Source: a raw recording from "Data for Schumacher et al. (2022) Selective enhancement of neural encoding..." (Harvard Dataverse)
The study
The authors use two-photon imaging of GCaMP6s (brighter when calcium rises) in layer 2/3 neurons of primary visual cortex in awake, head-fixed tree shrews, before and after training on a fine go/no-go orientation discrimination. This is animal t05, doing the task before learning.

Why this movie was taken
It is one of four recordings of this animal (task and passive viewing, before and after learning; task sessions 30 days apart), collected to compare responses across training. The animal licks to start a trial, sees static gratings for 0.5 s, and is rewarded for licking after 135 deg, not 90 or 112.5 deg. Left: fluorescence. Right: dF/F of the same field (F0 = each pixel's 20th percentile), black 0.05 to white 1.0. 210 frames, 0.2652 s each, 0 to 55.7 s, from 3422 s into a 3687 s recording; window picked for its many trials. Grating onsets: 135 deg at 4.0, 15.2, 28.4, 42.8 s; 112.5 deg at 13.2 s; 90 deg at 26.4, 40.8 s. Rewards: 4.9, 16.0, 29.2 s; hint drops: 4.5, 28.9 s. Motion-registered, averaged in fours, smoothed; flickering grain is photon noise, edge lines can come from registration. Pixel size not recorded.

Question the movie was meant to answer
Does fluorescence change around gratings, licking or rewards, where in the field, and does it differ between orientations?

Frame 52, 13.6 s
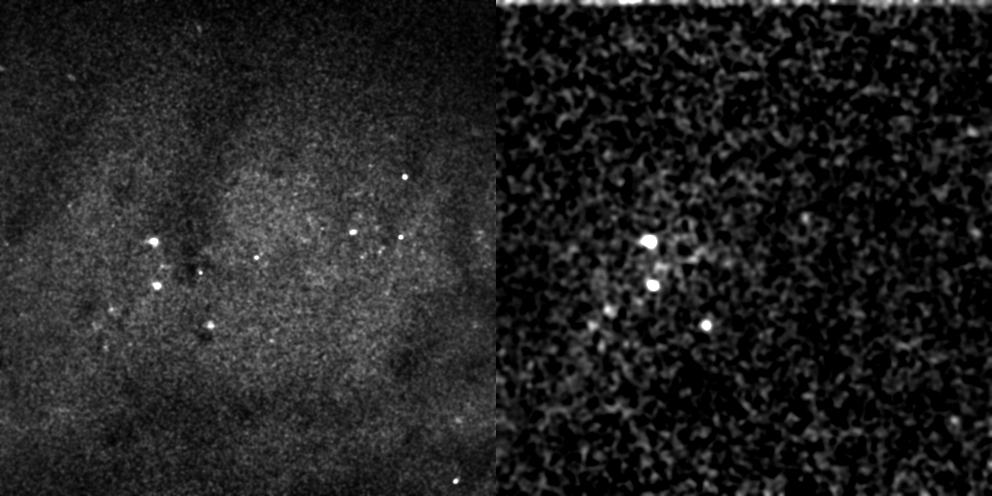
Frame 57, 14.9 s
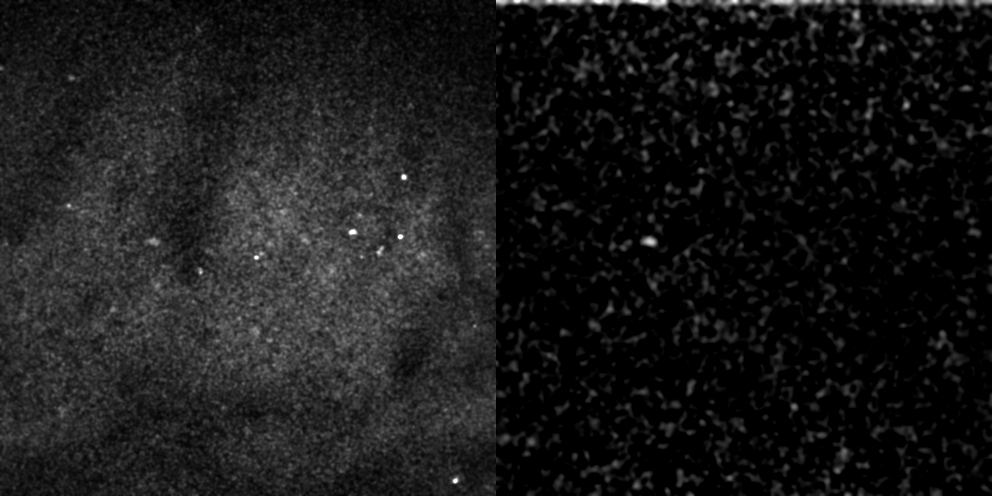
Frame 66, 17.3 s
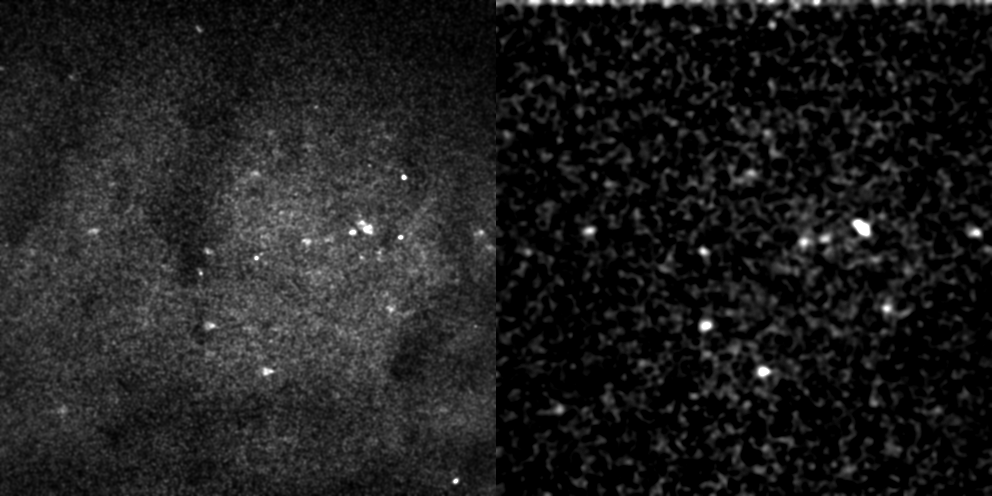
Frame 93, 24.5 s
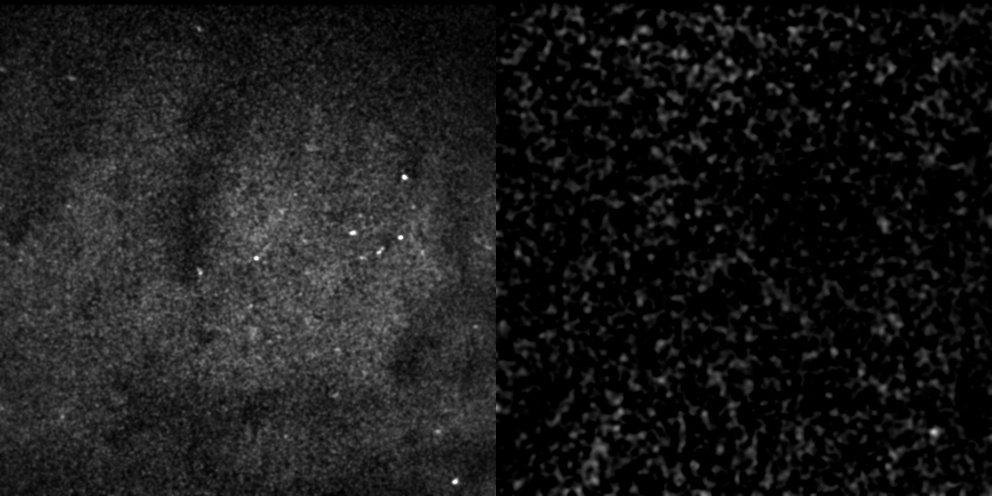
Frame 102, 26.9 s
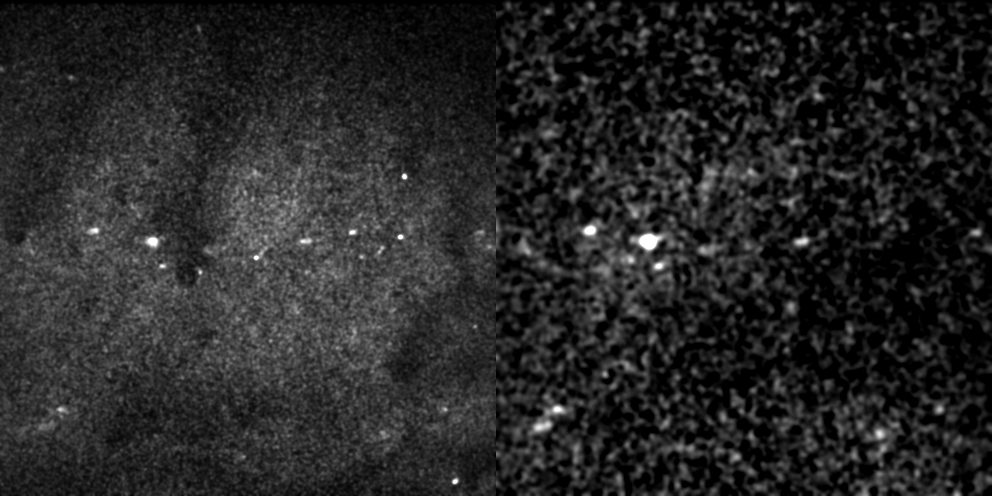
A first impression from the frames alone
A rest-only site fires in the quiet periods after trials, not in the grating responses. In the frames, one compact spot at the same position stands out at 9.3, 20.5, 22.1 and 49.3 s, and weakly at 55.4 s, each time when the rest of the network is nearly silent. It is not visible in the sampled 90, 112.5 or 135 deg responses or in the late rounds. Three of its appearances come about 4 to 4.5 s after a reward (4.9, 16.0 s) or after the fourth-trial late group starts (45.3 s). Note 19 suggested a depth shift for 49.3 s, but the site also appears at 9.3 s in the other registration-edge state, which weakens that. Inference: the cell may fire when the animal disengages, stops licking, moves its eyes off the screen, or when local suppression lifts. No matching event is visible in the sampled frames after the third trial.

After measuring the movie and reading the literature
A cell active between gratings, often during tissue shifts
One spot in tree shrew visual cortex, probably a single neuron, lights up between visual trials and almost never just after a grating, a spot at the matching place does the same 30 days later, and 8 of its 13 flashes came while the imaged tissue was shifted, so movement or focus may contribute.

First, the limits. The tests that would settle the cause (licking, pupil, body movement, depth, passive viewing) cannot be run on these files. And 8 of the spot's 13 peaks in two movies fall in the fifth of frames where the tissue was most displaced.

In this awake tree shrew many active spots in visual cortex follow the gratings. This one does not. It is a compact source about 7 pixels wide that brightens up to about threefold at one place, far above random pixels. Before learning it was active in 1 of 60 frames within 2.4 s of a grating and 43 of 150 others. The same measurement finds the 135-degree leader within 1.0 s of every 135-degree grating.

The first reading needs narrowing. The spot fires at 18 s, while a late-round cell is active, and after the third trial. Nothing shows that gratings push it below baseline. 'Not driven by these gratings' is supported; 'rest-only' is not.

After learning, three neighbouring cells show how the field moved and predict where the spot should lie. A weak source there peaks seven times and is active in 0 of 61 grating frames. Only 2 of 3,000 random places behave like this. The mean-level test is borderline alone (p about 0.07) and 0.0025 for both movies, with the first site chosen by eye. The fixed delay after trials fails in this movie.

Displacement is the main complication. The animal's tissue was displaced in only 9 of 121 grating frames, so still tissue explains part of the silence. Leaving displaced frames out, the contrast remains in direction (1/57 against 18/107; 0/55 against 18/134) but weakens to p=0.061 and 0.027. A focus artefact could explain most of the events after learning. It does not explain all: five peaks come without strong displacement, and before learning the spot is nearly dark at the largest displacement, peaking a second later. I infer, without behavioural data, that displacement reflects the animal moving and that the cell is partly movement or arousal linked. A cell tuned to an unshown orientation remains open.

Silence at gratings alone is common here (11 of 43 and 20 of 59 sites); silence with repeated firing is rare (1 of 43, 2 of 59). The nearest paper opened describes mouse VIP cells suppressed by high-contrast gratings and enhanced by running. What is left is one tree shrew example with a probable 30-day match. The source paper could not be opened.

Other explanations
1. AXIAL DISPLACEMENT (another structure enters focus), about 25%. For: 8 of 13 peaks in the most displaced fifth; 38 of 72 displaced non-grating frames active; post lag near zero, and median static puncta fall to 0.72-0.75 at 20.9, 41.6, 53.3 s. Against: 5 of 13 peaks without strong displacement; at the worst pre displacement (47.2-47.7 s) the site is at 1-16 and peaks at 80 a second later. It may explain most events in post, not all. No z-stack to test it.
2. CELL TUNED TO AN UNSHOWN ORIENTATION OR PLACE, driven by eye movement or ongoing activity, about 22%. For: only 90-135 deg shown; no eye data. Against, weakly: the clearly tuned neighbours within 75 px prefer 112.5 or 135 deg.
3. DISENGAGEMENT, END OF LICKING, REWARD TIMING: not testable without lick data. For: the three strongest pre peaks come 5-6 s after a 135 deg onset. Against: no fixed delay in post (p=0.47), one peak 14 s after a grating, one pre peak on an unrewarded trial (48.8 s).
4. CHANCE in a spontaneously active cell, about 7%: joint p=0.0025, but the site was picked by eye and undisplaced-frame p is 0.061 and 0.027.
5. PHOTON NOISE, under 1%.

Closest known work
NEAREST: PMC7591255 (opened): mouse V1 VIP neurons are suppressed by high-contrast gratings, have high spontaneous activity and are enhanced by running; suppressed-by-contrast cells are 1-5%. Same: quiet at gratings, active otherwise, possibly movement linked. Differs: mouse, drifting gratings, known cell type, suppression shown. What is left as new: one tree shrew site in a task, matched after 30 days.
PMC11015011 (opened): mouse V1 offsemble neurons are inactivated during stimuli and active spontaneously. Differs: ensembles, no task.
PMC6137817 (passages): V1 neurons responding at a reward location; ours is not shown to be reward locked.
PMC7237886 (passages): reward strengthens grating responses; no such cell in the passages read.
PMC6098074 (passages): calretinin cells; little overlap.
PMC13648356, PMC13752079: abstracts only.

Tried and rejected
Noise: rejected. In-plane slip: rejected. Suppression below baseline: not supported. Strict anticorrelation with the network: not supported. Fixed post-trial delay: fails in post. Identity with the brighter post site 152,296: rejected, 12 px off and without counterpart in pre. A stable rest network: 374,249 and 402,248 correlate in pre (0.53, 0.41), not in post (0.20, -0.14); 402,248 follows displacement more closely (r=-0.70) and may be a focus artefact. Uniqueness of silence: rejected. 11 of 43 pre sites and 20 of 59 post sites have at most 1 active grating frame; silence with at least 5 peaks is rare, 1 of 43 and 2 of 59, the site being one each time.
PROCESSING: averaging in fours, smoothing and dF/F scaling cannot create repeated compact peaks at one place, and traces came from the fluorescence panel. Single-plane imaging can let depth changes mimic events. The excerpts, picked for many trials, cannot show what the cell does in the rest of each hour.

